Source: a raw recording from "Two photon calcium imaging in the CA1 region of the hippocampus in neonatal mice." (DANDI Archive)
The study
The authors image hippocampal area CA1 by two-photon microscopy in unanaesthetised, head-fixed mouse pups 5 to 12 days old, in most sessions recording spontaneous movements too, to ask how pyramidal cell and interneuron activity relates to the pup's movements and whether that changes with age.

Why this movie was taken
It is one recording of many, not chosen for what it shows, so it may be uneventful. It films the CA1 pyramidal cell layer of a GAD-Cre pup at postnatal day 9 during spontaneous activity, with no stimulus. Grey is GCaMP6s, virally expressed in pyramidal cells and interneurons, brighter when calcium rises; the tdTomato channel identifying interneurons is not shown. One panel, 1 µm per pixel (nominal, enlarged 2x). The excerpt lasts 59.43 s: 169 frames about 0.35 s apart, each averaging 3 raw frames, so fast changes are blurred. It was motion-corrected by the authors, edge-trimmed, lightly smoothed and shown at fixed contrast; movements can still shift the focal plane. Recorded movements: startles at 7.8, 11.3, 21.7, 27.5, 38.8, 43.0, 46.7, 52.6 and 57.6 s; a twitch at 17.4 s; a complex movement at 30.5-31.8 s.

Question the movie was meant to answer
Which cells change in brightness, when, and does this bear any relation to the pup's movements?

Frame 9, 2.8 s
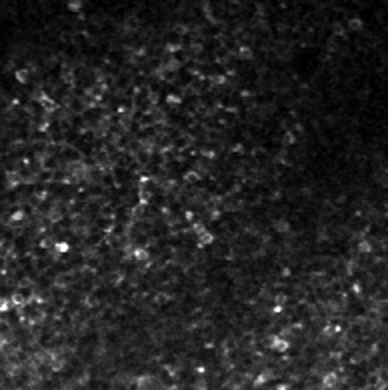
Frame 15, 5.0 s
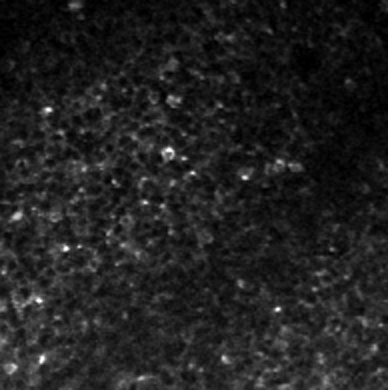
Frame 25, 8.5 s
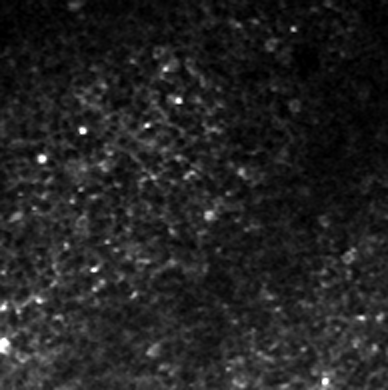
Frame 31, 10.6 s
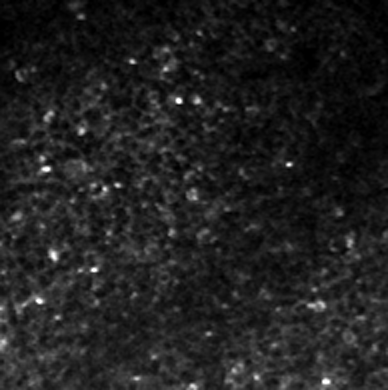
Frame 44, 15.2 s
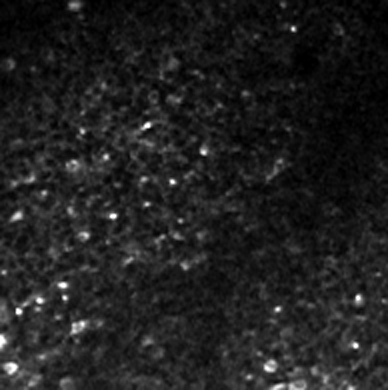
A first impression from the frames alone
The movement-following site sits out the internally generated layer-wide peaks. Frames: the site is dim at 2.8 s, near rest at 36-38 s and not visible as a bright spot at 52.0-52.4 s, the three brightest layer-wide states, all of which began without scored movement. It then rises after the next startle. Inference: its input may be largely separate from the drive behind spontaneous bursts, or it may be inhibited during them. This is a stronger claim than movement locking alone, because a generally excitable cell should join both.

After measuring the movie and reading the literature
Movement-locked spot skips layer-wide activity, as most cells do
In one minute of film from a 9-day-old mouse pup's hippocampus, one small spot lit up after each of ten startles and twitches and stayed dark during three layer-wide brightenings, but about 60% of the 366 spots measured also skipped all three, so this is no evidence that it is cut off from them or inhibited.

First, what could not be tested. Whether this spot has separate input or is inhibited needs many bursts and the interneuron label; this minute has three layer peaks and no label. The tests that could be run came out against a special relation.

The observation holds for one site. A compact spot brightens after 10 of 10 startles and twitches, by 65 to 148 grey levels, and joins 0 of 3 of the layer's brightest moments (+1 to +3). The image is stable, and an added transient of 30 levels would be detected in 3 of 3 peaks, though one of 20 levels in only 2 of 3. Its locking is real: circular shifts give at most 7 hits for the best of 366 sites.

The interpretation does not follow. By onset count 62% of 366 sites skip all three peaks; by amplitude 46-62%. Among sites with one movement-free onset 78% skip all, with 81% expected; among those with at least 8 onsets in total, 8 of 25 do. Skipping three is thus common, whichever match is used. Sites with 3-4 free onsets do cluster at the peaks more than random placement predicts, so the peaks are not empty, but one site missing them is unremarkable. By synchrony only two of the three exceed shuffled data.

As a group, movement-locked sites are not excluded. A first comparison leaned that way (10 of 14 joined none by amplitude; 11% vs 16% by onsets), but without the site itself and with free onsets matched they joined 13 of 78 chances, 12.5 expected. In the other movies 6 of 7 fully locked sites joined at least one movement-free peak, 7 of 20 chances against 3.3 expected. I correct my first count of 5 of 7, which used duplicated peaks and peaks beside movements.

Could processing have made this? Three-frame averaging (0.35 s) is short against the spot's seconds-long decay, so it should not hide a full response. The display clips the spot at its brighter peaks, which affects amplitude and size, not absence. Excerpting matters most: 507 of 12,500 raw frames give three bursts, and the spot was picked for its locking, so 0 of 3 could arise by choice of minute.

The nearest paper, PMC9363116, reports movement-associated cells, a switch at P9, and interneurons that stay activated after movement. An interneuron is a guess. The idea that body-coupled neurons are weakly population-coupled is published for motor cortex. Nothing new is established.

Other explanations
1) Separate input or low population coupling (about 9%). For: the site joined 0 of 3, its level correlation with the population outside movement is -0.23; by amplitude 10 of 14 other ROIs locked to at least 5 movements joined none vs 53% of all; by onsets 11% vs 16% per peak in the most locked 9, which include the site. Against: with the site excluded and free onsets matched the difference vanishes, and in other movies locked ROIs join at least as often as others.
2) Active inhibition during bursts (about 2%). No dip at 2.8 or 36 s, but a silent site has little floor; not testable.
3) Missed response by defocus, averaging or ring subtraction (about 1%). Shift at most 0.3 px; core pixels 83-98 vs 80-90 at rest. Injected transients of 30 levels were detected 3 of 3, but 15-20 levels only 2 of 3, so a weak response cannot be excluded.
4) Refractoriness: excluded; it refires within 3.5 s (7.8, 11.3 s) and was at rest before the first peak.

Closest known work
Nearest: PMC9363116 (opened): same dataset; movement-associated single cells are reported as a class, which covers what survives here. Their joining of movement-free bursts was not found there, and this clip does not establish anything about it. PMC6450901 (opened): motor cortex of freely moving rats; body-coupled neurons are weakly coupled to the population. Same idea, other area and age, large samples; our counts do not reproduce it. PMC9762703 (opened, passages): per-cell population coupling in CA1 at P4-P18; no split by movement locking seen. PMC10217913 (opened, passages): evoked and spontaneous early sharp waves almost identical in neonatal rat. PMC11082381, PMC7486410 (abstracts only): entorhinal drive; early-born GABA hub cells. Left as new: nothing established.

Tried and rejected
Focus or motion loss at the peaks (rejected). Own events at 36.4 and 50.6 s (rejected by eye). Amplitude tracking population size (rho 0.26, p 0.46). Layer-wide response to movement: onset rate 0.069 after movement, shifted 95% band 0.052-0.075, not above chance. Movement-locked ROIs joining less often than matched ROIs (not found). Peaks in other movies close to a scored movement (dropped, a check, after a check gave 11 of 21 with them included). Against simple random placement: ROIs with 2, 3 and 4 free onsets skipped all three less often than uniform (55, 28, 24% vs 64, 52, 40%), so more active ROIs do cluster at the peaks, partly because the peaks were chosen for activity.

